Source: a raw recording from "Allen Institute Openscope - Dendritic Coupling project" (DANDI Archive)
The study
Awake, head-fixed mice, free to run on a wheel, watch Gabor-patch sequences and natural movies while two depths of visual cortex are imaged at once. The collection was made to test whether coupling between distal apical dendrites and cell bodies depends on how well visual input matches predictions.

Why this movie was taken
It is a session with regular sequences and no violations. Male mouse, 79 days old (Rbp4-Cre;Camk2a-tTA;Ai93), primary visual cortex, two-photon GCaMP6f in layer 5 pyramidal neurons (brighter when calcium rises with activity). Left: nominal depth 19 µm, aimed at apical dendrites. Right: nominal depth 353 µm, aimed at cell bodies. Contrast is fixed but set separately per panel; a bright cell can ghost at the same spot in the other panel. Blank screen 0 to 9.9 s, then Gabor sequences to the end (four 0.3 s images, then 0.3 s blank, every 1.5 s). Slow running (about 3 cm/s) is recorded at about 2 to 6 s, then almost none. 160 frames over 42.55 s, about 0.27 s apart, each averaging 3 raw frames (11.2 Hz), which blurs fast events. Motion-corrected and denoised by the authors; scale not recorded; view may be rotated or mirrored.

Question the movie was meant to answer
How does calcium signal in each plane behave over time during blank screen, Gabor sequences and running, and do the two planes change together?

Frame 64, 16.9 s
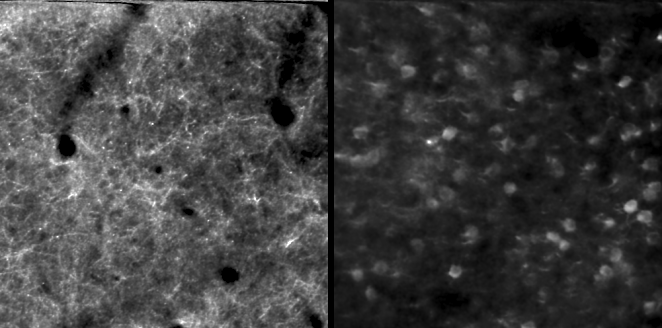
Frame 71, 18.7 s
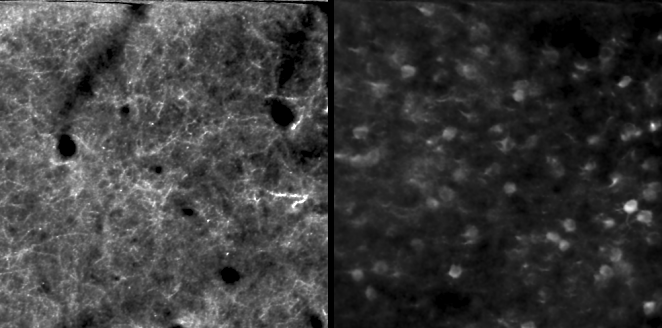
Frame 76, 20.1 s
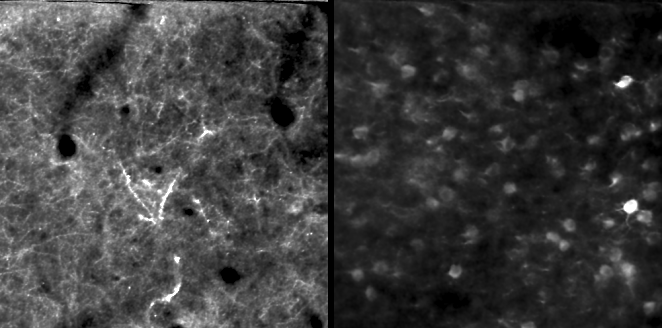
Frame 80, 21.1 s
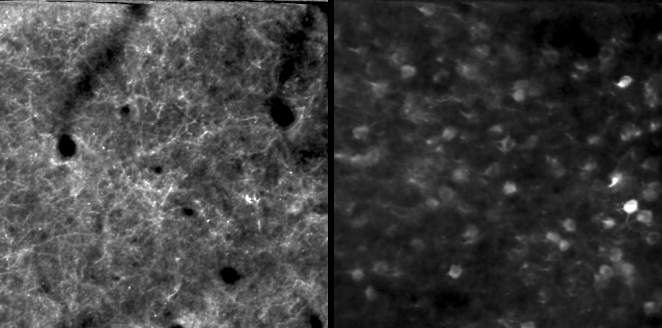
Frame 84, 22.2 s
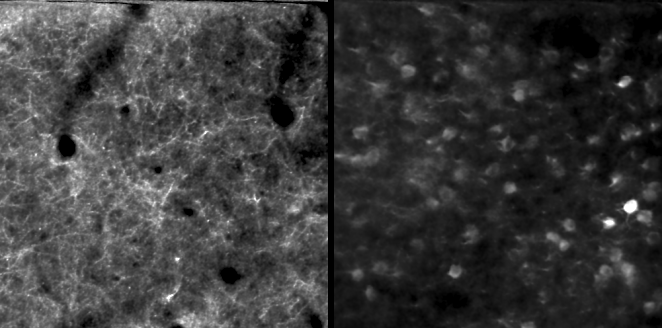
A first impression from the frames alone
A repeatable tuft set and one distant edge soma rise together on three of three occasions. The forks and vessel-side segment flash at 14.7-15.0, 23.0-23.3 and 41.2 s, and the edge soma brightens each time (notes: correlation 0.89, at most 0.43 when shifted). The third match came after the pairing had been proposed, so it acts as a small within-movie test. The star-shaped cell nearer the forks joins only once. The separation argues against ghosting. One neuron whose tuft is displaced from its soma is an inference; common input to two cells would look the same. If it is one cell, the differing rises and decays give a trial-by-trial coupling measure.

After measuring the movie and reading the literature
A cell body lights with its own displaced tuft
In one mouse's visual cortex, a set of dendrite branches near the brain surface lit up four times in two recordings made two days apart, and each time the same cell body about 330 micrometres deeper and well off to the side lit up too, so they very probably belong to one slanted neuron.

A layer 5 pyramidal neuron sends its apical dendrite to a tuft near the brain surface. In dense labelling, two separate planes cannot show which tuft belongs to which cell body. The first reader proposed one pair from shared timing. No z-stack, fill or full session was available, so identity stays an inference.

The observation holds. Two forks, a third spot and a segment beside a vessel flash three times in the 79-day movie, and the edge soma first rises in the same frame each time (56, 87, 155). No other deep spot rises at all three. The soma's light-leak ghost sits at its own position, away from the forks.

Three matches alone are weak: comparing every soma with every tuft spot, even shifted data give correlations up to 0.95. The better test is the same field two days earlier. With branch masks and template fixed from day 79, frames 61 and 62 of the day-77 movie rank first for the forks, and frame 62 for the vessel segment, as the same soma fires. That makes 4 of 4 tuft events. The match is imperfect: the vessel segment is displaced, and two other deep spots rise at that moment. Neither was active at all the day-79 events, so only this soma fits both days. Day 91 shows no clear event and tests nothing.

Anatomy agrees. The soma's tapering process points toward the tuft on both days. With this cell left out, other deep cells' co-active tuft pixels in this mouse sit about 110 px to the left at days 79 and 77, and 135 px at day 91. Single shuffles sometimes exceed this at days 77 and 91, and the test failed in the one other mouse, where 5 cells were usable.

I conclude that tuft and soma are one slanted neuron (about 90%). Two co-driven cells, or an unseen parent, remain possible. The star-shaped cell is not the parent: it fires once and has its own arbor. Averaging over 0.27 s hides any lag, so neither direction nor mechanism is tested.

The soma also rises weakly without the tuft, at day 77 frame 46 and perhaps in the last frame of day 79. Two small events cannot establish asymmetry, though they agree with Francioni et al. (PMC6974354): nearly all tuft events reach the soma, while about 40% of somatic events fade. The biology is known. What remains new is one pair matched by activity across two days in dense tissue, and a shared offset that might pair others; I found no paper on this dataset.

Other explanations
Two cells with common input: about 6%. Needs four shared events on two days, at different Gabor phases (0.32, 1.11, 1.31 and 0.26 s of 1.5 s), by a cell whose process and offset also fit. Not excluded without a trace.
An unseen parent just outside the right edge, or at a depth between the planes, co-active with this soma: about 3%; not excluded.
The star-shaped cell: rejected. It joins once and has its own left-side tuft.
The P77 ring-shaped cell: rejected. It was already bright before frame 61, and P79 cells at its place have r of 0.01-0.09 with the forks.
Chance after searching many pairs: under 1% after P77 (inference); before it, a real concern.
Crosstalk, motion, flicker or display: under 1%. The ghost lies elsewhere and thin branches rise against their own surround.
Projection, averaging or excerpting: each plane is a single optical section, not a projection, so stacking did not create the match. Averaging 3 frames (0.27 s) could make events a fraction of a second apart look simultaneous, hides lag, and could not create the repeated shape. The authors' denoising could smooth traces but acts on each plane's movie; spread between planes is not expected (inference). The 42 s excerpts limit the counts and could hide unmatched events.

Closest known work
Nearest: PMC6974354 (Francioni et al. 2019, opened in passages). Same: V1 layer 5, awake mice; branches of one tuft co-fire (r = 0.92); almost all tuft events are seen in the soma while about 40% of somatic events, mostly small, fade toward the tuft. Differs: sparse labelling, traced neurons, planes 170 um apart. Left as new: one activity-matched pair in dense Rbp4 labelling, planes 334 um apart, found again two days earlier, with a shared lateral offset in this mouse.
PMC10860604 (opened in passages): same project line; compartments not from the same neurons.
PMC10192216 (opened in passages): tracks regions over days; segments of one neuron may be split within a plane.
PMC13537764 (opened in passages): merges tuft segments by correlation; the passages read give no parent-soma assignment.

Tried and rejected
Extra fork events at 19.3 and 42 s: another tuft and background. Lower fork and lower-right dendrite as part of the set: own time course (r with soma 0.19 and 0.24). P77 frame 127: a deep cell and its ghost. P77 frames 48-50: a neighbouring cell; only frame 46-47 is this soma. Plain boxes moved to P77 were contaminated by other dendrites (soma r 0.30-0.63). Self-drawn P77 masks: circular, replaced by P79 masks. Offset test in mouse 621602: 5 usable cells, did not pass. My first version called the P77 tuft plane otherwise quiet and this soma nearly alone; a check shows another deep spot just as strong.

